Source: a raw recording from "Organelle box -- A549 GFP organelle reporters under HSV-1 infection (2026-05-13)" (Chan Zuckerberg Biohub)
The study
Live A549 human lung adenocarcinoma cells, each well carrying one GFP-tagged organelle marker, were left uninfected or infected with mCherry-tagged herpes simplex virus 1 (HSV-1) at MOI 3, and imaged on a spinning-disk confocal every 3 h. The collection pairs organelle reporters with label-free phase, viral and nuclear channels.

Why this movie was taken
It is one of 9 uninfected control fields (well A4) for the VPS35 marker, for comparison with 15 infected fields (well B4). No virus was added to this well. Four panels show one field: top left, GFP-VPS35 (retromer/endosomes), maximum projection that may not span the cells' whole depth; top right, label-free phase, one plane; bottom left, the virus's mCherry channel, one plane, shown as a control here; bottom right, Hoechst (DNA), one plane. Scale 0.352 µm per pixel. Only 8 frames, at 0, 3, 6, 9, 12, 15, 18 and 21 h after virus was added to the infected wells, so cells can move, divide or detach unseen between frames. Contrast is fixed across movies; fluorescence has gamma 0.7 and bright parts can saturate. Bleaching, drift and focus are uncorrected. Fields of one well may overlap and are not independent replicates.

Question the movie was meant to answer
Without virus, what do the VPS35 signal, the nuclei and the cells' shape and number do over 21 h, if they change at all?

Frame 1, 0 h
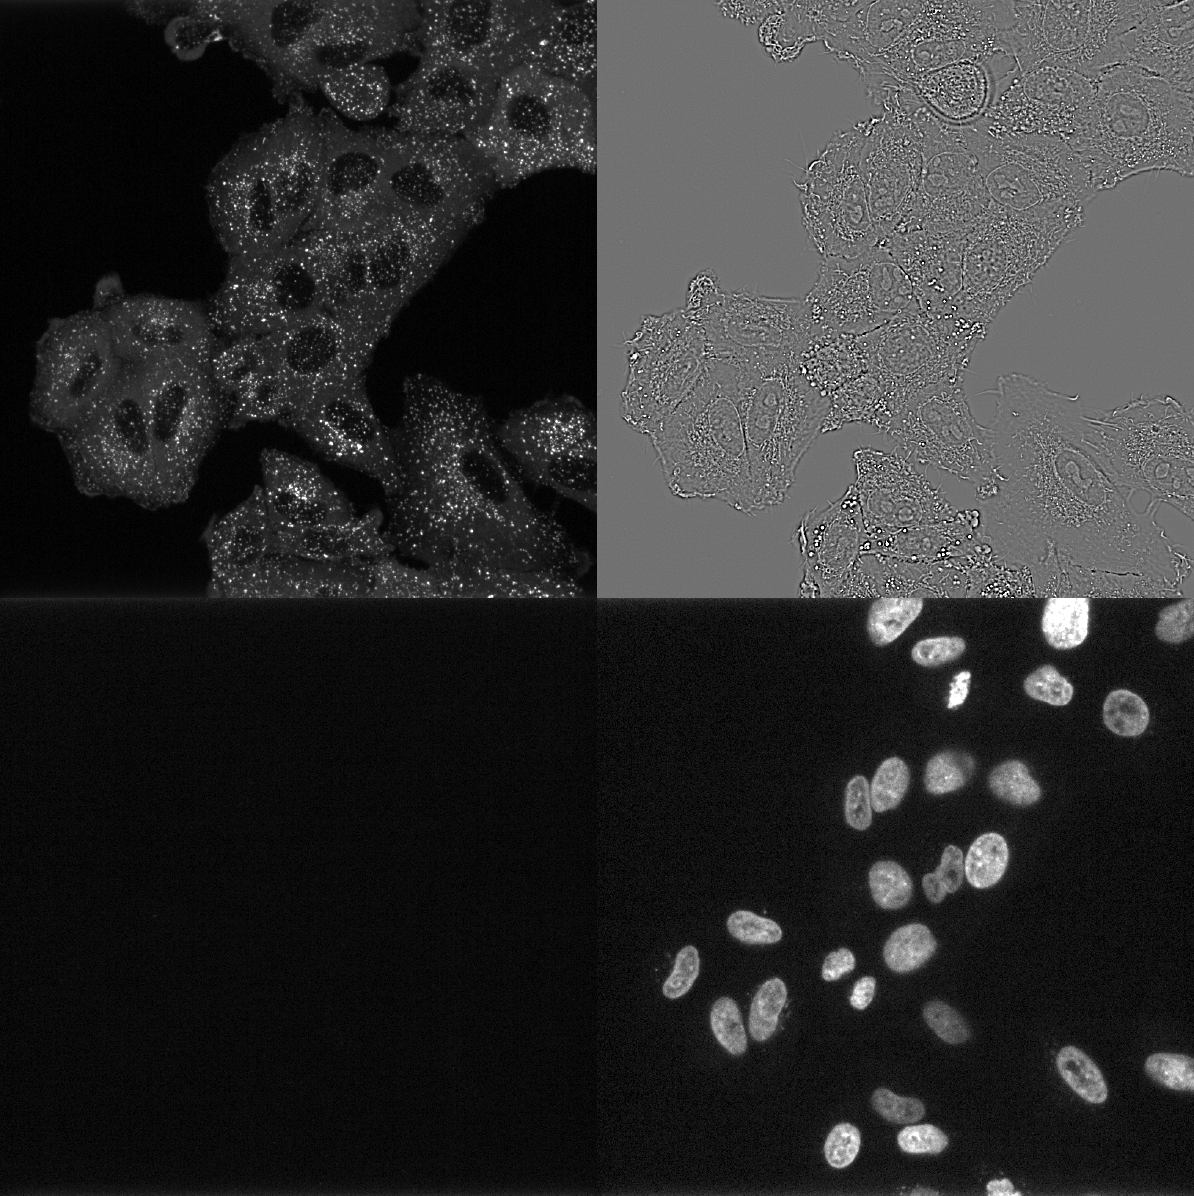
These A549 cells are growing as flat epithelial islands with bare substrate around them, so they have room to spread and divide. VPS35 is the core subunit of retromer, which assembles on endosomes and sorts cargo such as receptors away from lysosomes, back to the Golgi or the plasma membrane. It cycles between cytosol and membrane, and both pools are visible: some two thousand GFP-VPS35 puncta, presumably endosomes, over a diffuse cytosolic haze that the nuclei largely exclude. The puncta are scattered through most cells and densely packed beside the nucleus in some interphase cells, as expected where microtubules gather endosomes. Cells differ in brightness and clustering, so any later change must be judged against this spread.

The population is cycling. Near the top, a rounded cell holds a compact, intensely Hoechst-bright bar of chromatin, most likely a metaphase plate seen edge-on, and its VPS35 puncta are still present throughout the cell. Mid-island, two small, paired nuclei probably belong to daughters just out of mitosis. Most other nuclei are smooth interphase ovals with visible nucleoli; one is lobed. The mCherry channel is empty, as it should be without virus. The control now tests how far growth, movement and time alone alter this endosomal pattern over 21 h.

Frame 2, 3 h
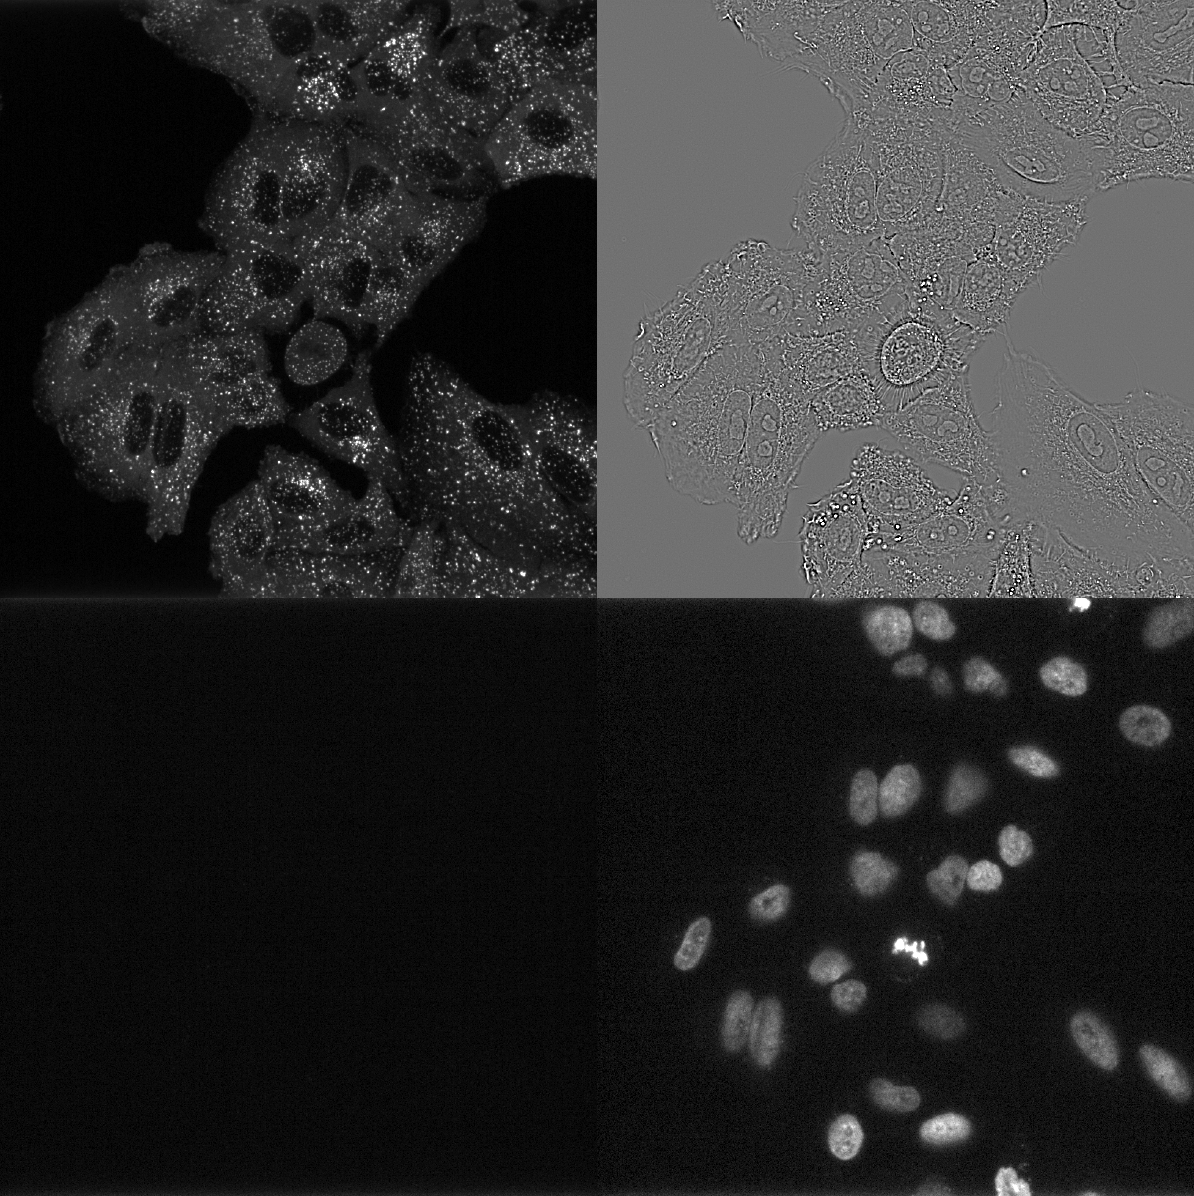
The island is dividing quickly. The top metaphase cell has finished: two small cells now lie side by side where it stood, one with its nucleus in two pieces or lobes and the other with a notched nucleus. Each holds one dense VPS35 cluster against its nucleus, so they are most likely the two daughters, with endosomes regathered around the centrosome after division. On the island's right side, a large bright interphase nucleus has been replaced by two small round ones, so that cell most likely went through mitosis entirely between frames; its daughters show no such dense cluster. The paired small nuclei noted at 0 h have enlarged, which supports calling them new daughters.

Mid-island, another large nucleus has condensed into bright, irregular clumps. Its cell has rounded up on retraction fibres without blebbing, so prometaphase is likelier than death. Its VPS35 looks finer and more diffuse than in the earlier metaphase cell, perhaps from endosome dispersal or VPS35 release, though the projection may miss some of the taller cell. A bright chromatin mass at the top edge is probably another mitosis.

Elsewhere, margins spread and puncta persist. General Hoechst dimming and softening may reflect focus or bleaching. mCherry remains empty.

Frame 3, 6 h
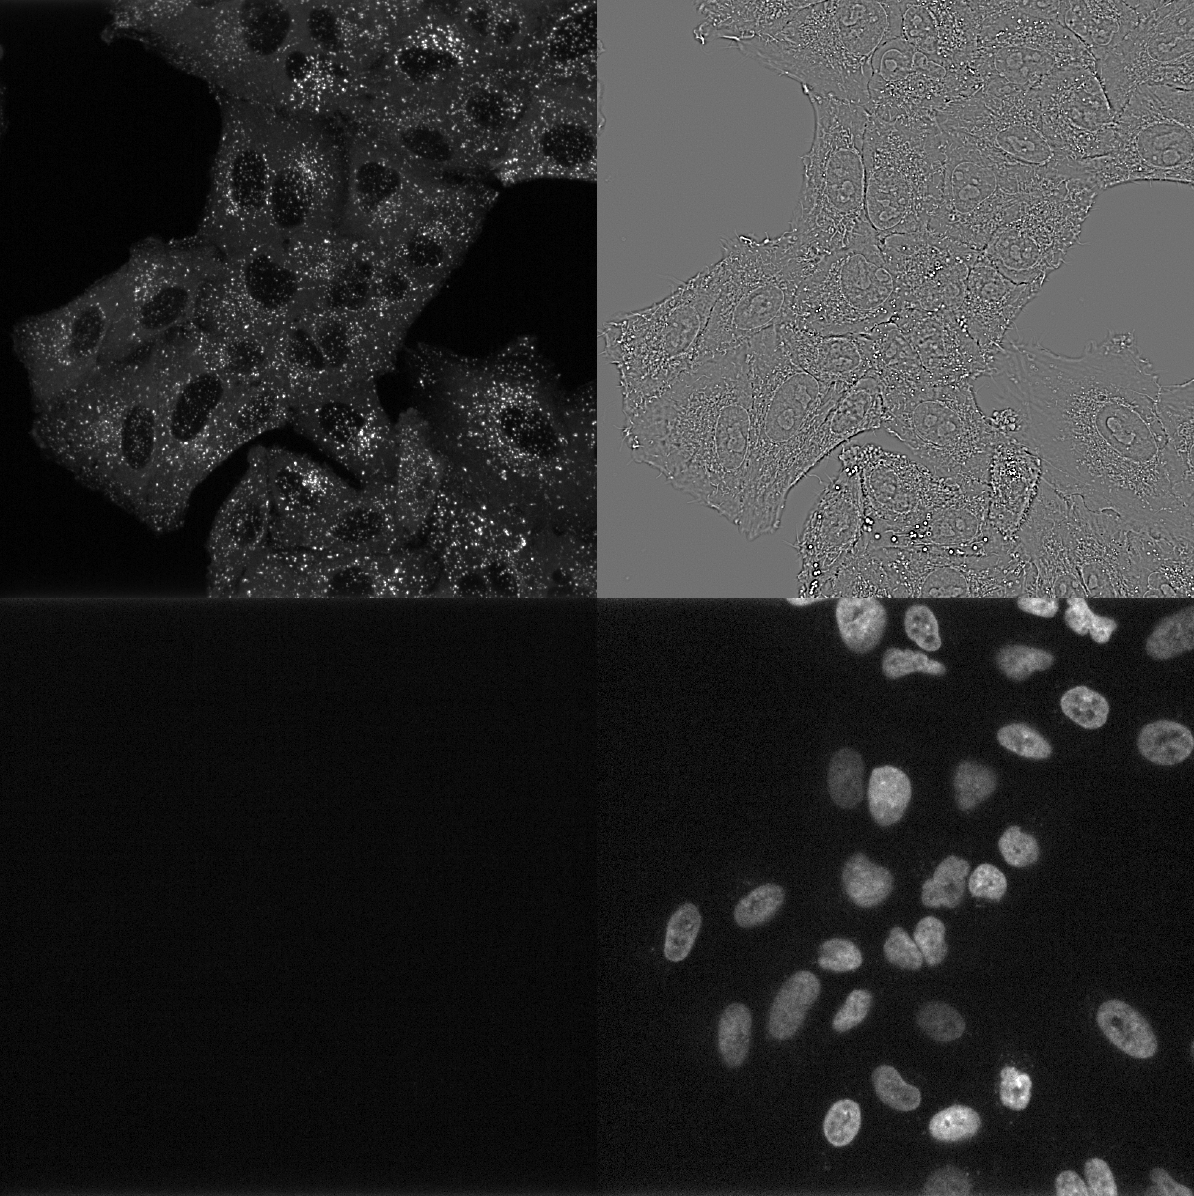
The mid-island cell has completed mitosis. Two apposed, unequal-looking nuclei with decondensed chromatin lie where its condensed chromosomes were, the cell has flattened back among its neighbours, and discrete VPS35 puncta surround the nuclei again. That confirms prometaphase rather than death, and shows its fine, diffuse VPS35 pattern was temporary, whether from dispersal or cell height. The top-edge mitosis has probably resolved too, leaving interphase-like nuclei there.

The island keeps spreading, unevenly: parts of its left margin have advanced up to about 10 µm while others have hardly moved, and paired nuclei there have drawn apart as their cells move. In the large cell at right, puncta are now denser around the nucleus, perhaps because its shape and polarity have changed. A narrow, granular cell has probably moved up from the lower edge; its small, bright, clumped nucleus could mean stress or early death.

The upper nucleus that was in two pieces at 3 h is now clearly one lobed body, so it is one daughter of the 0 h metaphase cell, and the neighbour with its own VPS35 cluster is most likely its sister. Both cells keep their clusters, so this gathering lasts for hours. Hoechst edges have partly sharpened, so focus explains some of the earlier softening, but the nuclei have not regained their 0 h brightness, which leaves bleaching or dye loss possible. mCherry remains empty.

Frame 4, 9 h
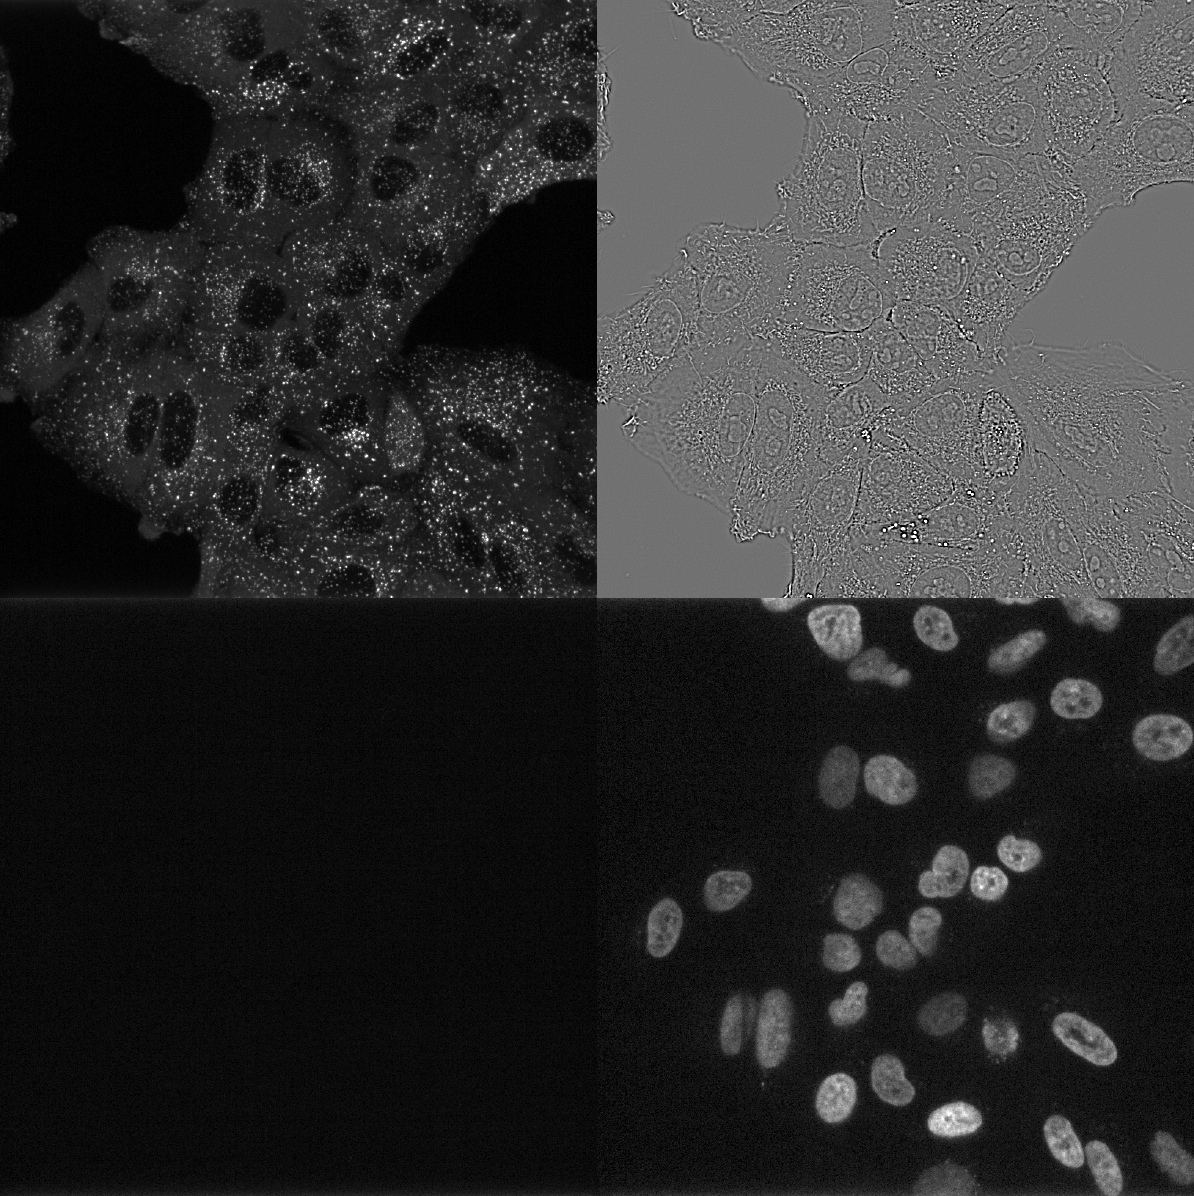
The islands are closing up by spreading and migrating. The cleft between the main island and the cells below has almost sealed, and the large cell at right has extended a broad fan of lamella over the bare patch beside it. Its VPS35 puncta, denser around the nucleus at 6 h, now reach farther across the spread cytoplasm, so that clustering was at least partly reversible and probably followed cell shape. Across the field, the mixture of puncta and cytosolic haze persists.

No mitotic figure is visible, and nuclear number is about steady. Mid-island paired nuclei have separated a little further. The upper nucleus is still lobed with a knobby end, so one daughter of the 0 h metaphase cell has kept a misshapen nucleus, while its sister beside it has a single smoother one. Both still hold a dense VPS35 cluster against the nucleus, at least 6 h after they were first seen as daughters.

The narrow granular cell has compacted into an oval and shifted about 15 µm toward the mid-island. Its nucleus is dimmer and speckled, and its VPS35 haze is raised with little nuclear shadow. Stress or early death remains possible, though extra height or overlap could add haze. mCherry remains empty, so this is not evidence of infection.

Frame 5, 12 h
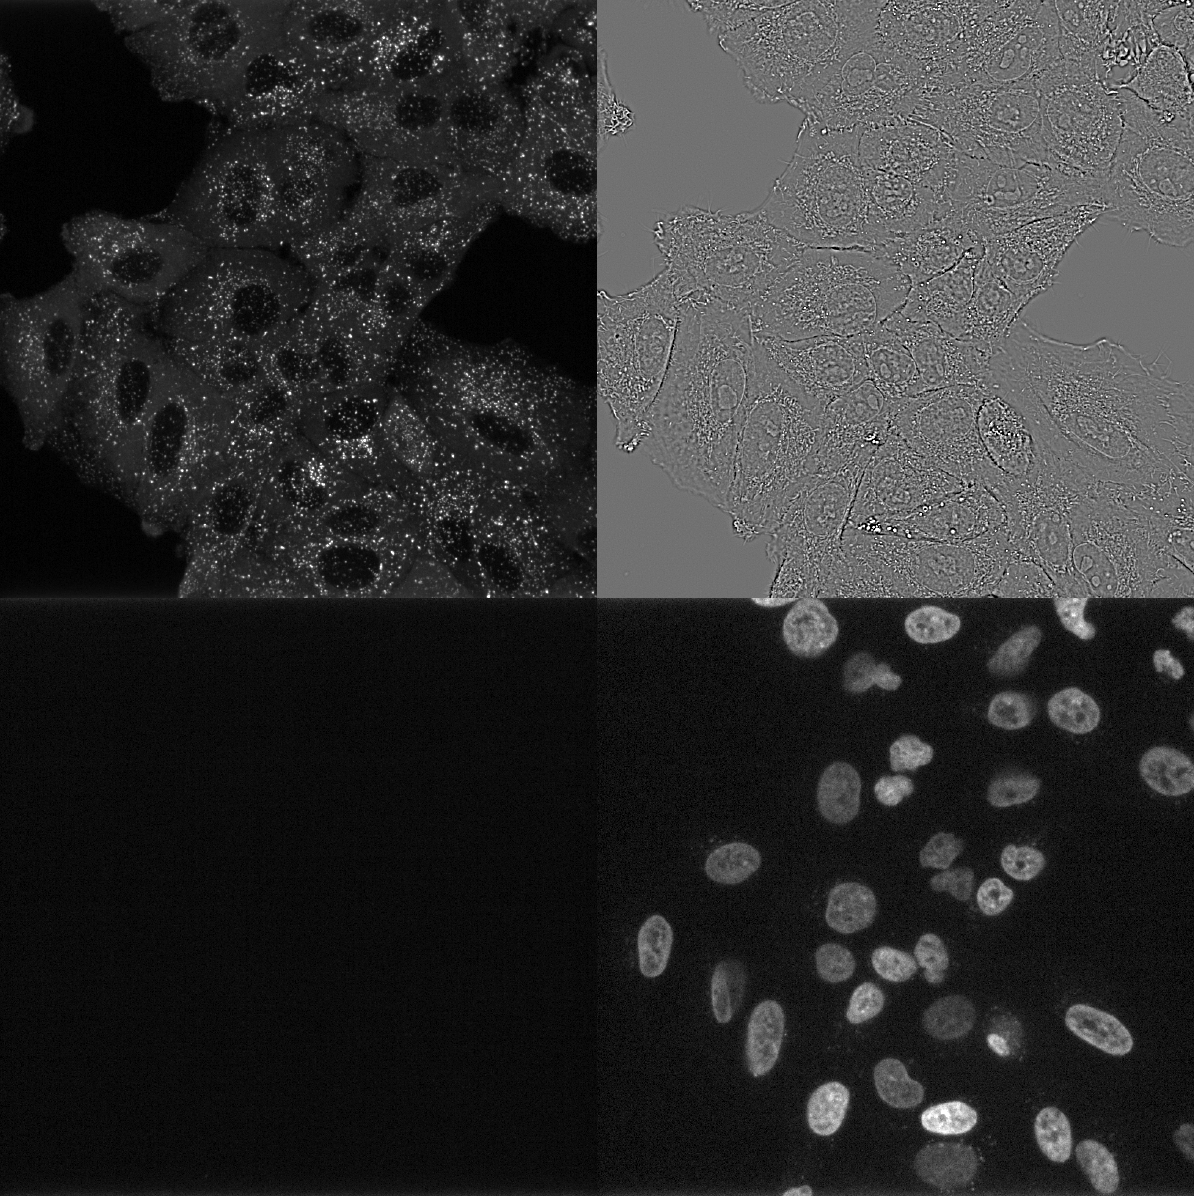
Division has resumed. Right of the tall oval nucleus in the upper island, one large nucleus has given way to two small, bright, lumpy ones in flattened cytoplasm, so that cell most likely passed through mitosis between frames. VPS35 puncta surround both daughters without a dense cluster, so strong perinuclear gathering is not a constant feature after division here. Two small nuclei at the upper right edge, among refractile cell borders, are probably another new pair. Mid-island, a nucleus with a side lobe is now two dim, irregular nuclei; division or separation of overlapping nuclei could explain this.

In the granular cell, the single Hoechst plane now shows a small, bright body beside a fainter haze and cytoplasmic specks. Chromatin collapse (pyknosis) is possible, but a nucleus tilted or lifted partly out of the plane in a rounding cell would look similar, and the cell keeps its sharp oval outline and VPS35 puncta. Stress or death cannot be separated here.

At the left margin, cells have shifted apart, opening a notch. Elsewhere VPS35 keeps its mixed punctate and cytosolic pattern, and mCherry remains empty.

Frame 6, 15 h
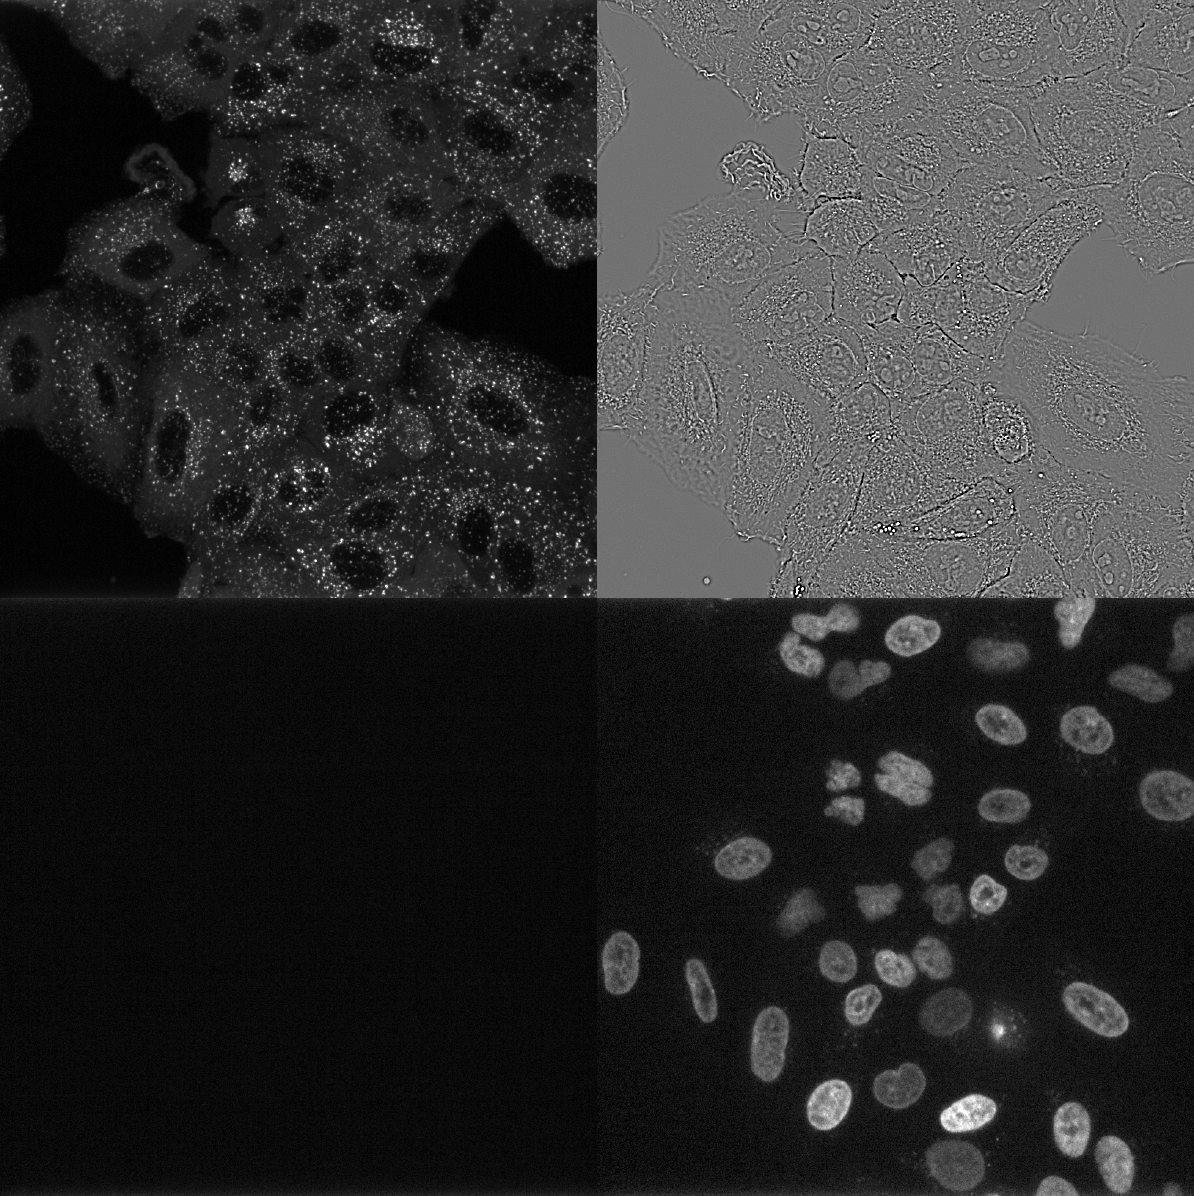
The island has divided at least twice since 12 h. The tall oval nucleus in the upper island has become two small, crumpled nuclei in sharply bordered cells, each with VPS35 puncta gathered into one tight cluster against its nucleus. Lower down, a large round nucleus has become two irregular nuclei in larger, separate cells whose puncta are scattered. The first pair looks younger, so its clusters may reflect endosomes drawn to the centrosome after division, as in the daughters first seen at 3 h. Those older daughters still hold their clusters 12 h on, however, and some interphase cells have had clusters from the start, so tight gathering is neither confined to young daughters nor always brief. At the upper left, another large nucleus has probably divided too.

The two daughter nuclei noted at 12 h now lie pressed together as one deeply cleft body. Label-free contrast shows separate outlines along the cleft, so tight apposition or overlap is likelier than failed cytokinesis, which is not excluded.

The granular cell has shrunk and rounded; its brightest chromatin is a small spot in haze, and its VPS35 is mostly diffuse. At the left margin, a wrinkled, VPS35-positive fold without visible Hoechst sits at the leading edge of a living cell, probably a folded lamella. Elsewhere VPS35 keeps its pattern, and mCherry remains empty.

